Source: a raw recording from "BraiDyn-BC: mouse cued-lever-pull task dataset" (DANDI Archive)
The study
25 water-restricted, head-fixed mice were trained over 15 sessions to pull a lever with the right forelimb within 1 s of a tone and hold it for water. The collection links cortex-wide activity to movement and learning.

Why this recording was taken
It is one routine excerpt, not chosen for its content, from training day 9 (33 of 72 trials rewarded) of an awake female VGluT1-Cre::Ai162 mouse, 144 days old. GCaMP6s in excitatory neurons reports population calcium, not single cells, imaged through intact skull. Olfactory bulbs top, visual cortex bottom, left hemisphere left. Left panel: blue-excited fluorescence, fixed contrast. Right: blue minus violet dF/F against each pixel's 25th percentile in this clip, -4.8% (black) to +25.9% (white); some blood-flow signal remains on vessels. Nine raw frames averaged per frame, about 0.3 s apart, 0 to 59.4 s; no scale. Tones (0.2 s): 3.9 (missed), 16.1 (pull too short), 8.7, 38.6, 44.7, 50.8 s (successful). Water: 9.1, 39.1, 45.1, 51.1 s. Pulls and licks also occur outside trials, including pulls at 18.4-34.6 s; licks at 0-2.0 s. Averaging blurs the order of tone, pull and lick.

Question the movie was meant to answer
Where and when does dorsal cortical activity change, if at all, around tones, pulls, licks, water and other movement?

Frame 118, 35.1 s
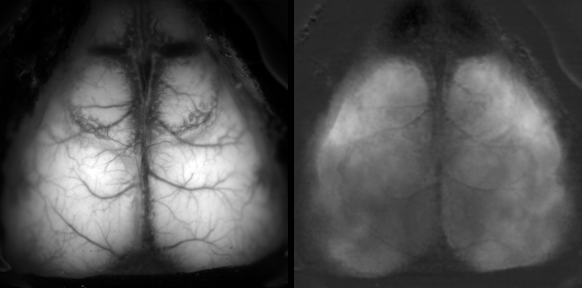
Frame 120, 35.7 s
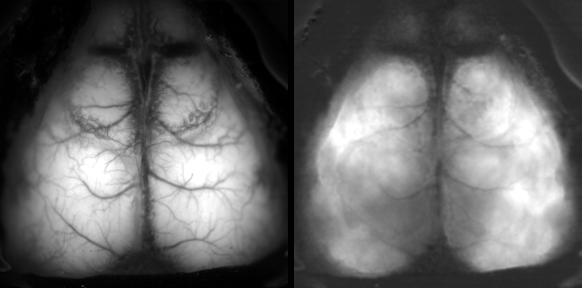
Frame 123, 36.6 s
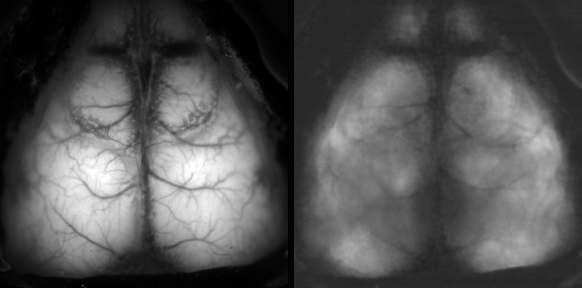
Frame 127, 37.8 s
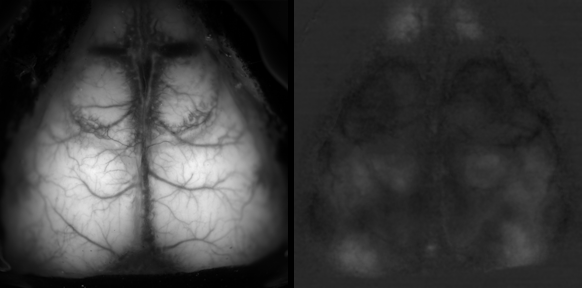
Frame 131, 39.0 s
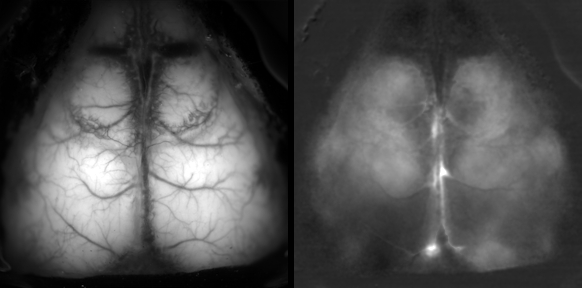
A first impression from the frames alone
The broadest cortical activation may mark re-engagement, separating a lick-free period from three successful trials. Seen: from 34.8 s frontal-lateral cortex rises on both sides, and almost all dorsal cortex follows by 35.7 s. There is no tone, water or lick, and body load is low. The preceding period (about 18-35 s) is lick-free, has repeated pulls outside trials, mostly visual, whisker-like or midline activity, and dim olfactory bulbs. Afterwards the bulbs recover, licking resumes and the next three tones are all answered. Established: arousal and facial movement can activate dorsal cortex broadly. Inference: the event may accompany a switch from disengaged to engaged behaviour, beyond any movement it reflects. This is one event, and the long tone-free gap may itself be set by task rules.

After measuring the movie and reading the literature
Whole-cortex surge is real; re-engagement link unsupported
A roughly two-second surge of activity across nearly the whole upper surface of one mouse's brain is real, but it followed a small lever pull and only 1 of 8 comparable surges in other recordings was followed by a rewarded trial, so nothing shows that it marks a return to the task; its cause was not tested.

The cause of this event is untested, and the claimed link to re-engagement found no support. Seen is one event in one movie: between 34.8 and 37.5 s nearly all dorsal cortex brightens, peaking at a global 15.1% at 35.7 s with 87% of cortical pixels above 8%. Frontal-lateral cortex is strongest early. Its lead over posterior cortex, about 0.28 s, is about one averaged frame. Motion (<=0.06 px), subtraction (uncorrected blue rises 14.2%) and repeated frames do not explain it. Nine-frame averaging blurs the order but cannot make a surge lasting several frames.

The interpretation fails on four points. First, the event was not free of action: a lever pull is logged at 34.6 s, one frame before the rise. That pull is not a sufficient cause, since other brief pulls in the gap changed global signal by -3.0 to +5.5% against +14.7%, and a random onset would follow a pull within 0.5 s 26% of the time.

Second, disengagement was not measured. A pull between trials delays the tone by 3-4 s. The mouse pulled from 18.4 to 34.6 s, and the next tone came 4.0 s after the last pull. No trial was offered.

Third, the olfactory bulbs do not switch. They trail global signal by about 0.6 s throughout (r=0.57), rise also after the 28 s event, and are again below baseline at 38.1-40 s.

Fourth, similar broad events occur in 4 of 5 other movies, and 1 of 8 with a later tone was followed by a hit. One mouse that never licked and missed all 11 tones shows them too. Tones preceded by an event were hits in 1 of 7, others in 7 of 21; at other thresholds 3/12 vs 5/16 and 0/3 vs 8/25. These counts are small and confounded by mouse, so they do not show a negative effect either.

I favour movement and arousal (about 60%). In 6 of 6 movies global signal follows body load (r=0.45-0.80), and pull-triggered rises beat shifted pulls in 3 of 6. Against this, the event itself occurs at low load (0.7, then 0.4), so an arousal surge with little movement remains open (about 25%). Limb cortex and bulb were also lower in the gap than before or after, so a real state difference may exist.

Whole-cortex movement activity is known (PMC8324299), as is pupil-linked bulb signal in an example session of this dataset. What is left is a description of one low-load, frontal-led surge. Face video, pupil and full-rate load across the session, with movement-matched controls, would decide it.

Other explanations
1. Arousal surge or micro-arousal with little movement, ending a lower-arousal period: about 25%. For: low load, dim bulbs (the authors say bulb traces match pupil dilation in an example session), low limb S1. Against: the mouse was still pulling; no pupil or EEG.
2. Re-engagement switch beyond movement or arousal (first reader): about 7%. For: miss, hit, short pull before; three hits after; limb S1 outside licks -0.5% at 18-34.5 s vs 2.5 before 16 s and 5.5 after 42 s, bulb -1.1 vs 2.8 and 4.6. Against: no trials offered in the gap; it pulled at the 16.1 s tone just before; bulb is down to about -2.7% at 38.7 s; three hits at the session rate (33/72) have probability about 0.10. Other movies: 1 of 7 tones preceded by an event since the last tone was a hit, against 7 of 21 without (>60% threshold). The result depends on threshold (3/12 vs 5/16 at >50%; 0/3 vs 8/25 at >70%) and is confounded by mouse: within day 13 it is 0/3 vs 1/3, within rec_16130977 1/2 vs 1/4. So there is no evidence for the claim, but no proof against it either. rec_16130670, which never licks and misses all 11 tones, still shows such events.
3. Epileptiform event of GCaMP mice: about 2%. Against: about 1.5 s at half height and single, while such events are brief (<200 ms in mouse definitions) and recur at about 0.1-0.5 Hz; authors report none.
4. Motion, blood-flow, averaging or display artefact: about 2%. The remaining 4% is unassigned.

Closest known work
Nearest: PMC8324299 (opened, passages): movement-related activity across the whole dorsal cortex by widefield imaging. Same: global, movement-linked. Differs: averaged wheel-task trials, no single surge between trials.
PMC12307678 (opened, passages): same dataset, pull-aligned activity in many areas, bulb trace like pupil. Differs: trial averages.
PMC9671502 (opened, passages): widefield imaging of self-initiated lever pulls and spontaneous limb movements. Differs: decoding before movement.
PMC13326863 (opened, passages): spontaneous whisking with subtle body twitches precedes pupil dilation. Differs: auditory cortex only.
PMC7758730 (opened, passages): engagement relates to a global loss of 3-6 Hz fluctuations. Differs: sustained state.
PMC11016285 (opened, passages): disengaged and optimal states last minutes and relate to pupil and movement. Differs: no cortical imaging in the passages read.
PMC5604087 (opened, passages): much briefer epileptiform events.
PMC13738511 (opened, abstract only): resting rotational mode predicts whether a cued pull follows. Differs: ongoing phase.
Left as new: only the description of one frontal-led surge at low measured load, with no demonstrated meaning.

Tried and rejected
Artefacts: frame shift, saturation, repeated frames and subtraction do not explain the event. Projection: none, it is a planar widefield image, though light from different depths mixes. Averaging nine raw frames (0.3 s) cannot create a rise lasting several frames but blurs pull-versus-activity order and the 0.28 s anterior lead. The 25th-percentile baseline and the 60 s excerpt set the zero and amplitude; 'broadest' holds only within this clip, and hit sequences are cut by clip ends.
Lever pull alone as full cause: rejected. Bulb recovery as lasting marker: rejected. Template match after registering day 13 to day 9 (image correlation 0.97): best other match in the main clip 0.76 at 36.9 s on its own tail, then 0.75 at 9.0 s; day 13 best 0.84 at 20.4 s (6.0% global), and 0.73 and 0.72 at 27.9 and 18.3 s (11.7, 13.4%): related, not identical.
Corrected from the first version: '1 of 9 events' is 1 of 8 after merging adjacent frames; the template value 0.76 was assigned to 9.0 s, where it is 0.75; half-height width is about 1.5 s; a lick-free, frontal-led event does exist in rec_16130670.
Searches found no paper on a single frontal-led surge marking re-engagement.

